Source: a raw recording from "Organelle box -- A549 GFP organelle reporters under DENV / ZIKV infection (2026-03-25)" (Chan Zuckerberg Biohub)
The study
Live A549 human lung adenocarcinoma cells, each well carrying one GFP-tagged organelle marker, were imaged in 3D every 6 h on a spinning-disk confocal under Dengue virus infection, Zika virus infection or no infection (two control wells). The collection records organelle reporters alongside label-free phase in these conditions.

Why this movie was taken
It is one uninfected control field (well B1) among 18 control fields with this marker; nobody chose it for what it shows. Left panel: GFP-tagged NPM1, a marker for the nucleolus, as the archive's maximum projection, which may not span the whole cell depth; it is reduced in size and shown with gamma 0.7 and fixed contrast, and the brightest parts can saturate. Right panel: the same field in label-free phase, one plane, reconstructed from brightfield. Scale 0.353 µm per pixel. Only 4 frames, at 0, 6, 12 and 18 h after the first frame, so cells can move, divide or detach unseen between frames. Bleaching, drift and focus were not corrected. The machine-predicted nucleus and membrane channels are not shown.

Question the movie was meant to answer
Without virus, what do the NPM1 signal and the cells look like over 18 h, and what, if anything, changes, as a baseline for the infected wells?

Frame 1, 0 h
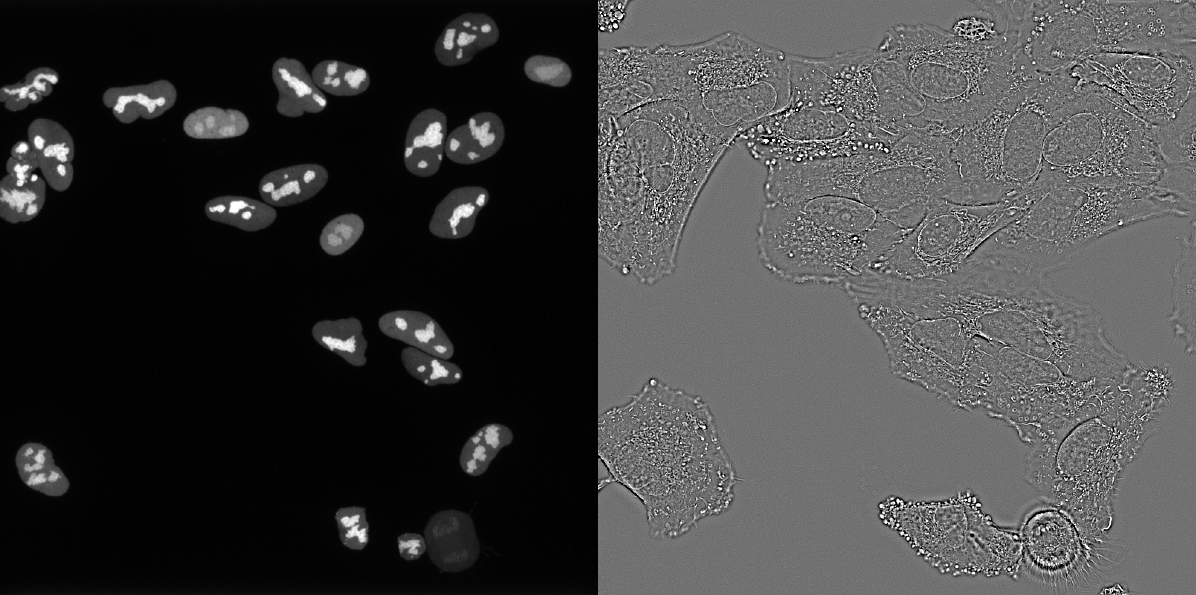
These are A549 lung carcinoma cells, and GFP-NPM1 reports their nucleoli, where rRNA is transcribed and ribosomal subunits are assembled. In other work, NPM1 forms pentamers that condense with rRNA and ribosomal proteins into the outer granular component, while exchanging constantly with a dilute nucleoplasmic pool. Because that condensation depends on ongoing rRNA synthesis, NPM1's distribution can reveal nucleolar stress. This uninfected well asks how much nucleoli vary without Dengue or Zika virus.

Most cells are in interphase with assembled nucleoli: one to several dense, lobed NPM1 bodies stand out from a weak nucleoplasmic pool. Their irregular outlines fit active ribosome production, probably with several rDNA-bearing chromosome regions sharing a fused nucleolus, although a still image cannot measure synthesis. A few nuclei hold fainter nucleoli in a brighter nucleoplasm, so NPM1 is less concentrated there; cell-cycle stage, mild stress or clonal differences could explain this.

One cell is in mitosis. It has rounded up on retraction fibres, and its NPM1 is spread through the cell, with two faint bands that suggest separating chromosome sets coated with NPM1, probably anaphase. The other cells are spread in a loose sheet, with open substrate for growth and migration.

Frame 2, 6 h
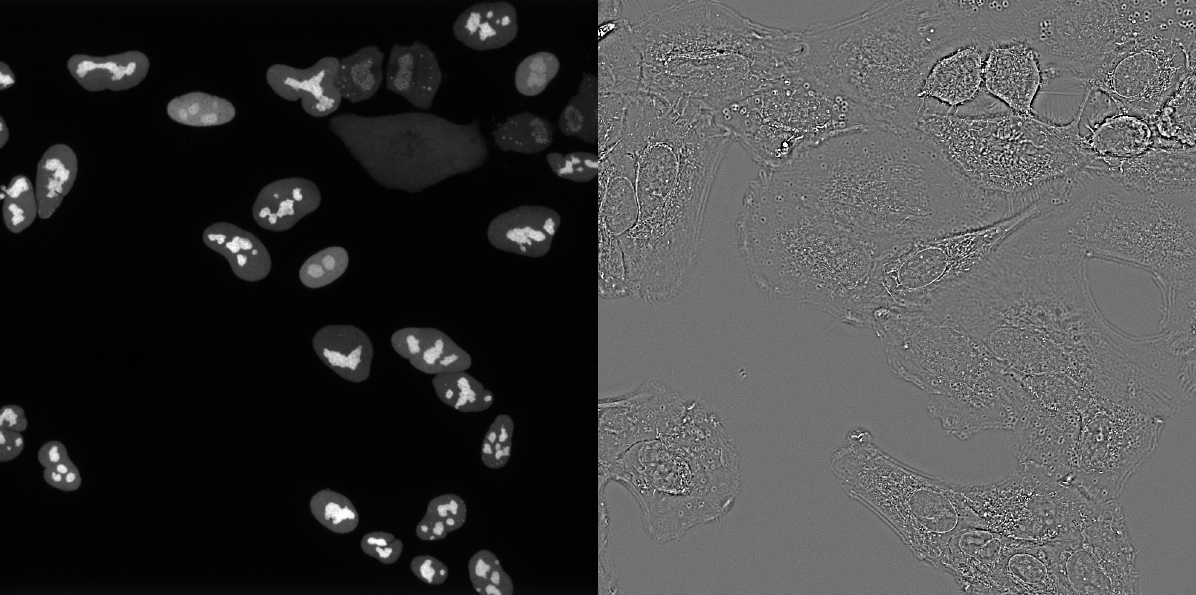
Several cells have taken their nucleoli apart or are rebuilding them, so uninfected cells disperse NPM1 simply by dividing. One large cell now has weak NPM1 throughout its still-spread body, with no nucleoli and faint dark gaps near its centre that may be chromosomes, suggesting early mitosis after nuclear envelope breakdown. In other work, CDK1 silences rRNA transcription and phosphorylates NPM1, loosening its RNA binding.

Two neighbouring cells, and a probable second pair near the field edge, show the reverse step: NPM1 gathers in grainy reforming nuclei, probably as prenucleolar bodies, while cytoplasmic specks resemble leftover nucleolus-derived foci. They look like daughters in telophase or early G1.

The rounded cell from 0 h is gone; flat cells nearby have compact nucleoli, so it probably completed division, though its daughters cannot be traced. The weakly contrasted nuclei persist, which makes a brief cell-cycle state less likely; in one, the nucleoli are now two rounder bodies.

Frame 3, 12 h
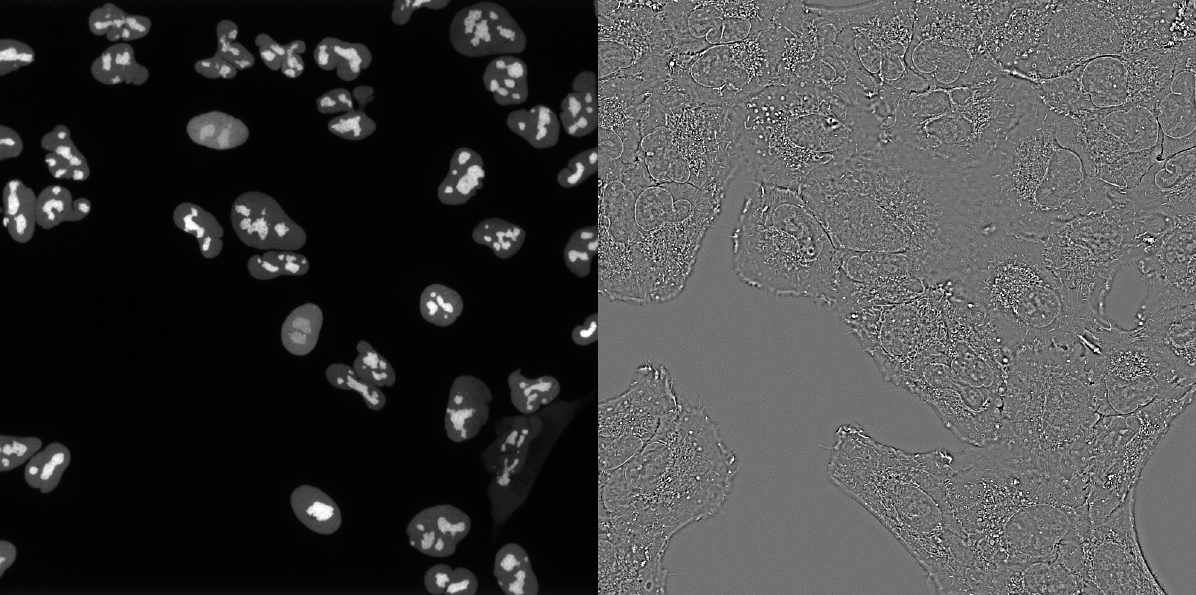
Cells that had dispersed NPM1 at 6 h have probably finished dividing. The telophase-like pairs are gone, and the crowded upper region holds lobed nuclei with compact nucleoli and almost no cytoplasmic NPM1. This fits prenucleolar material fusing around rDNA as rRNA synthesis resumes, although lineages cannot be traced. Over half of the isolated nuclei are now indented, against about one in five at 6 h. In the most extreme case two nucleolus-bearing parts and a pale, stalked lobe without a nucleolus sit around one patch of organelles and together match one ordinary nucleus in area (about 190 µm²), so this is probably one cell's multilobed or fragmented nucleus. In other work, nuclear blebs typically form within 12 h of mitosis [PMC13761373].

Elsewhere, one spread cell has NPM1 throughout its cytoplasm, yet its lobed nucleus keeps an outline, elongated nucleoli and a nucleoplasm nearly twice as bright as the cytoplasm. Mitotic breakdown would erase that boundary, so interphase nuclear rupture is likelier; incomplete reimport after division is possible.

Two weakly contrasted nuclei persist. If one is the cell with rounded nucleoli at 6 h, they are irregular again, weakening the case for progressive stress. Nuclei increase by about a third in 6 h, probably too fast for division alone, so cells also moved in.

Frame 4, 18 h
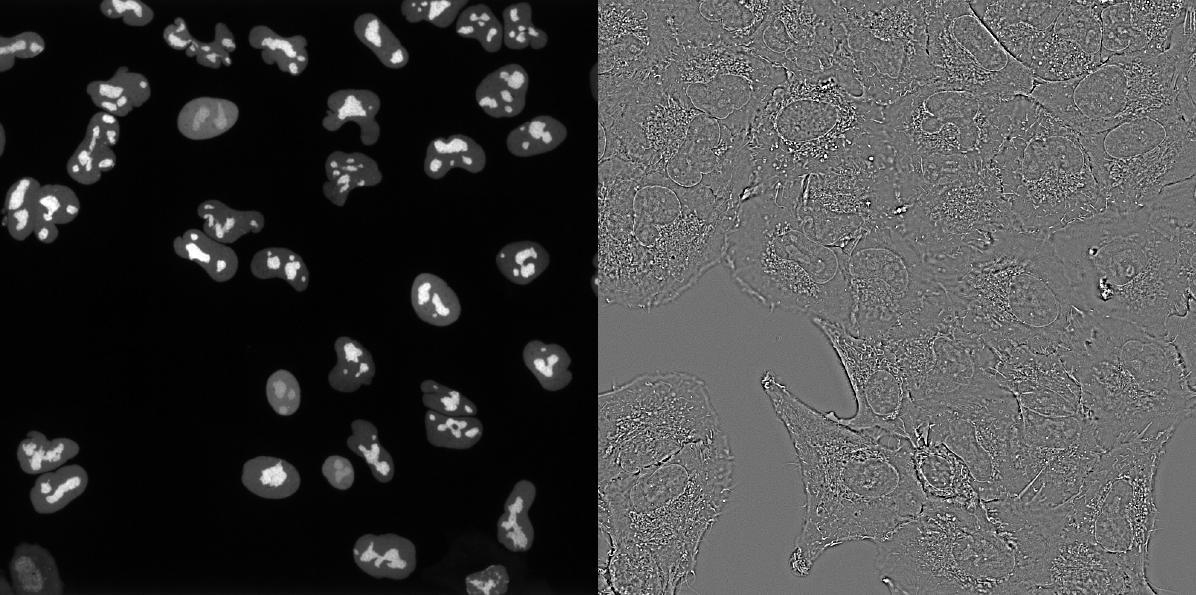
One weakly contrasted cell has probably divided and passed this NPM1 pattern to both daughters. The single such nucleus in the middle of the sheet at 12 h is replaced by two nearby, both smaller (about 155 and 105 µm², against 200 µm²), with the same dim nucleoli in a bright nucleoplasm; one daughter's cell body is still compact. Immigration is possible, but inheritance would point to a stable clonal difference, perhaps in the reporter itself, rather than stress. The similar nucleus higher in the sheet persists.

The leaking cell is not at its former place, and the nucleus now beside the same gap has compact nucleoli and no cytoplasmic NPM1; whether it is the same cell, resealed, cannot be told. A nucleus at the lower edge has irregular nucleoli with small satellite specks and very faint NPM1 in its cytoplasm, and a second faint cell body adjoins it. This resembles an early-G1 pair finishing NPM1 reimport, though recovery from rupture would also fit. At the opposite lower corner, one cell has a grainy nucleus without discrete nucleoli and NPM1 with specks in its cytoplasm, like the pairs at 6 h, so it is probably rebuilding nucleoli after division.

Most nucleoli remain dense in often lobed nuclei as cells spread into gaps, so the baseline is steady nucleolar organization with scattered, asynchronous dispersal.

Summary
Nucleoli assemble as NPM1 condenses with rRNA and ribosomal proteins around sites of ribosome production, and in other work they come apart when CDK1 silences rRNA transcription in mitosis [PMC4449194]. In these uninfected A549 cells, most nuclei keep dense, irregular NPM1 bodies about six times brighter than the nucleoplasm in all four frames. At 0 h one rounded cell, probably in anaphase, has NPM1 spread through its body. At 6 h one large cell has NPM1 dispersed throughout, while a neighbouring pair and a probable second pair gather it into grainy, reforming nuclei. By 12 h that region holds lobed nuclei with compact nucleoli, which fits completed division and reassembly, and another cell has NPM1 in its cytoplasm although its nucleus keeps an outline and elongated nucleoli, probably a ruptured nucleus. At 18 h most nucleoli are again compact; two edge cells look like early G1. The visible nuclei increase from about two dozen to nearly forty and bare substrate falls from about a third of the field to a tenth. Most of the gain comes between 6 and 12 h, so both division and immigration probably contribute.

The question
The movie answers this partly. All four frames show the same baseline: bright, lobed nucleoli in most nuclei, a dim nucleoplasm, spread cells and a growing sheet, with no field-wide shift in NPM1. What changes is local: dispersal or reassembly in single cells in every frame, and more indented nuclei from 12 h. Infected wells must therefore be compared by the fraction of cells affected and by mitotic state, because dispersed NPM1 alone does not indicate virus. Six-hour gaps prevent lineage tracing and rates, and one field cannot show well-to-well variation. NPM1 position also does not measure rRNA synthesis.

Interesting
First, two to four nuclei per frame have faint nucleoli only about twice as bright as their bright nucleoplasm. They form a separate class with no intermediates, carry similar total reporter, and nuclei with the same low contrast occur in the other control well. One apparently becomes two between 12 and 18 h, suggesting an inherited state, such as altered reporter or NPM1 binding. NPM1 entering the nucleoplasm is a stress hallmark [PMC5133708], but these nucleoli do not progressively round up, as they do when RNA polymerase I is inhibited [PMC10513380]. I am fairly sure of the class and its persistence, less of the inheritance. Frequent imaging, single-cell cloning, antibody staining for total NPM1 and an rRNA-synthesis label would test it.

Second, about half of the isolated nuclei are indented at 12 and 18 h, against about one in six before, and one at 12 h is split into two parts and a pale lobe without a nucleolus. Other uninfected fields also contain lobed nuclei but show no such clear rise, so the cause is probably local: crowding, recent division or missegregation. Confidence is moderate. A lamin and DNA label would separate these.

Third, the cell with cytoplasmic NPM1 but residual nucleoli at 12 h fits a ruptured nucleus better than mitotic entry, because its nuclear boundary survives; one still image cannot exclude incomplete reimport after division. Imaging every few minutes with an NLS reporter, cGAS or BAF, and phospho-histone H3 would decide.

